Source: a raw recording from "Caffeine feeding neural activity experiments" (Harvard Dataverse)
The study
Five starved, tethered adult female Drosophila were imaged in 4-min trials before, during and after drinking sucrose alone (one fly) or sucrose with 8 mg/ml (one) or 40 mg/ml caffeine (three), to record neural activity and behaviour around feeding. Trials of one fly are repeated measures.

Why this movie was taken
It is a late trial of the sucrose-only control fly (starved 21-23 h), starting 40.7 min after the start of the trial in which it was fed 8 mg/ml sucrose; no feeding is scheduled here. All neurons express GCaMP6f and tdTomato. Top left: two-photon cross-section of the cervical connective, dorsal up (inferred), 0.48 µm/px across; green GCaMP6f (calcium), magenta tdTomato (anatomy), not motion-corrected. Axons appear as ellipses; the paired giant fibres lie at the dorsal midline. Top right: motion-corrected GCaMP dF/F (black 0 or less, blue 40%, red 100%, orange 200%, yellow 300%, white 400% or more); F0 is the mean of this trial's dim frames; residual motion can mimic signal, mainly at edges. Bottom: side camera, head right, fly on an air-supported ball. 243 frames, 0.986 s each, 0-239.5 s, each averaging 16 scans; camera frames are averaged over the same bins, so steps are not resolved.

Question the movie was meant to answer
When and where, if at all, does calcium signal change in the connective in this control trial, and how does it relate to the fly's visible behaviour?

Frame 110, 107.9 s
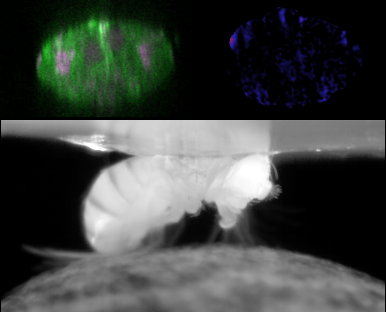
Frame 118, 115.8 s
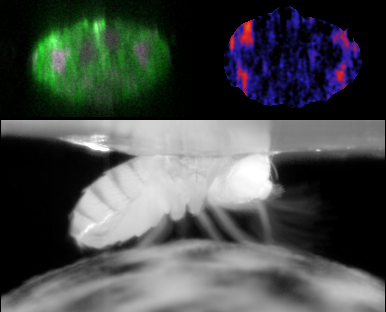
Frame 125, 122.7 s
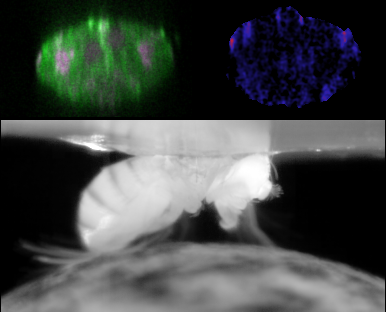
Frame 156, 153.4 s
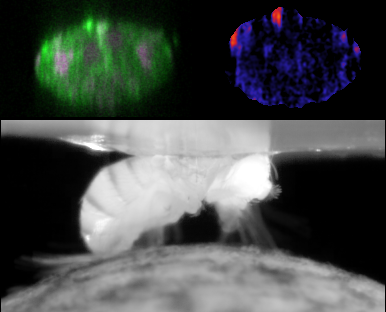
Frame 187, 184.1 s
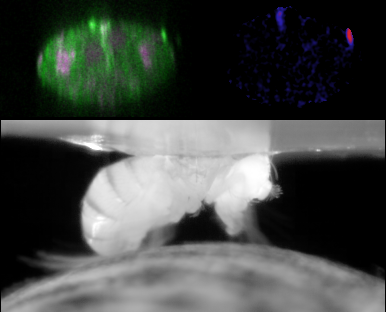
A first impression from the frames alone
Flank axons are nearly silent during a recurring hindleg-sweeping, rounded-abdomen state although legs and ball move. Seen: at 107.9-108.9, 122.7, 129.6, 143.5, 157.4, 163.3, 177.2, 184.1, 191.0 and 197.9 s the abdomen is rounded and the legs and ball blur, often with hindlegs trailing behind the abdomen, yet both flanks are near baseline. Stepping with a lengthened abdomen at 115.8 and 150.4 s raises both flanks to about 100-200%. Known: most brain-derived descending axons encode walking rather than hindleg or abdominal movement (PMC9605690). Inference: this is a separate motor state, perhaps posterior grooming or pushing on the ball, run mostly by ventral-cord circuits with little descending drive. That the quiet also covers ascending axons is less expected, because moving legs should still send feedback.

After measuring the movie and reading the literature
Neck nerve flanks quiet during hindleg sweeping
In 11 of 12 bouts in which one tethered fly swept its hind legs behind a rounded abdomen, nerve fibres along both sides of its neck connective were much less active than in nearby walking, although the ball blurred about as much; its front legs were also nearly still, so the cause is open.

What could not be tested comes first. Forelegs are nearly still in most hindleg-sweep frames, and no frame has equally still forelegs with a moving ball and no sweep (33 vs 0). So the quiet flank may reflect foreleg stepping stopping rather than the hindlegs sweeping. Axon direction is also unknown with pan-neuronal labelling.

What is seen: a sucrose-fed fly repeatedly rounded its abdomen and swept its hindlegs behind it while the ball moved. In 11 of 12 such bouts flank calcium was well below nearby stepping (3.8-15 vs 20-36%); in one single-frame bout it was not. Frame medians were 7% in sweep, 31% in stepping, 2% at rest; matching ball blur gave 7 vs 39%, and rounded-abdomen stepping stayed bright.

Could processing have made it? dF/F is decoded from a colour display clipped at zero (53% of left-flank pixels in sweep, 17% in step, 69% at rest), which shifts values but is common to all states. One-second averaging hides steps and mixes transitions, so matched blur is not matched speed. Residual motion could inflate edge signal in walking, but frames with shift under 3 px still gave 27 vs 7%, and tdTomato was flat. These make a pure artefact unlikely, not impossible.

Against the reading: stepping frames with raised proboscis-region brightness are quiet too (9.3%, n=14), sweep frames without it reach 16%, and at intermediate foreleg haze the gap is only 13.7 vs 21.9%. A right dorsolateral spot exceeds nearby stepping in 4 of 13 threshold bouts, a left paramedian spot in 9 of 13.

Repeats: one sustained bout in the same fly 21 min earlier, 7 vs 33%. In another, unfed fly, one curled-abdomen run shows lower flanks with unreduced core; in a second run the left dorsolateral axons are as bright as in walking (44 vs 46%). That fly is a mixed replicate, and the connective as a whole is not quiet in it.

The best explanation (inference, 0.65) is a switch from walking to a posterior programme with loss of walking-state activity in lateral axons. This is expected: descending neurons predominantly encode walking over posterior movements (PMC9605690), ascending neurons encode state with no joint-angle signal found (PMC10076225), and brain activity rises with walking but little with grooming (PMC6395010). The passages read in Hermans et al. do not describe it. What is left as new is small: a pan-neuronal, blur-matched case in one fly, with a mixed second.

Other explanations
1. Foreleg stepping, not hindleg sweeping, sets flank activity. For: r 0.75; at foreleg haze 8-15 the gap shrinks to 13.7 (13) vs 21.9% (7). Against: with forelegs moving and ball slow, flank is only 17% (34 frames), so foreleg motion alone is not sufficient. Not excluded; 0.4, overlapping the main reading.

2. Proboscis/head state. For: stepping frames with raised proboscis-region brightness are 9.3% (14), sweep frames without it 16% (10); r -0.71. Raised brightness may simply mark brief pauses. Not excluded; 0.2.

3. Motion artefact: walking shifts the connective and inflates edge dF/F; centroid is the best single correlate (r -0.85). Against: shift-matched 27 vs 7%, flat tdTomato, G/R agrees. May enlarge the effect; sole cause 0.07.

4. Different ball speed or direction. Blur is matched, but blur does not give speed; 0.15.

5. Axons leave the plane: tdTomato unchanged, rounded stepping bright; 0.03.

6. Decay, bleaching or drift: alternates bout by bout, rises within a frame; 0.03.

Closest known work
Nearest: PMC9605690 (opened): about 60% of descending neurons encode walking, none best encode posterior movements, and a direct walking-versus-posterior comparison (Fig. 2 suppl. 1a) finds they predominantly encode walking; some overlap is put down to indicator decay. Same: weak posterior signal in the connective. Differs: posterior movements were rare and only descending axons were imaged. Left as new here: repeated posterior bouts with all axons labelled, ball blur and tdTomato checked, in one fly plus a mixed second fly.
PMC10076225 (opened): ascending neurons mostly encode self-motion states, no joint-angle encoding found; hindleg rubbing/abdominal grooming classified but rare in some lines; mean activity per behaviour is in Extended Data Fig. 7a (text only; not seen). It removes the surprise about missing leg feedback.
PMC6395010 (opened): brain-wide activity rises with walking but only locally with grooming; same principle in the brain.
PMC6197219 (opened): pan-neuronal connective imaging, and walking/grooming regression maps of the nerve cord; no flank-versus-hindleg result in passages read.
PMC4393157 (opened): dopaminergic descending neurons fire with movement of all legs, foreleg bias; flies included hindleg kicking and rubbing. A partial counter-example.

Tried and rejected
Rounded abdomen as sole cause: rejected, rounded stepping keeps flanks bright. Out-of-plane loss: rejected by flat tdTomato. Image shift: does not remove the effect. Decay and time since onset: rejected. Fixed spared dorsal set: withdrawn as a firm claim; paramedian spot above nearby stepping in 9 of 13 bouts, equal across states in the earlier trial (26.5 vs 26.4%), dorsal midline up in 1 of 2 runs of the second fly. Paramedian spot as hindleg-specific: not supported (r 0.26; also on in walking). Right-rim ROI missed the bright spot; re-measured. Foreleg matching: tried, comparison cell empty or small. Further literature searches found no direct report.

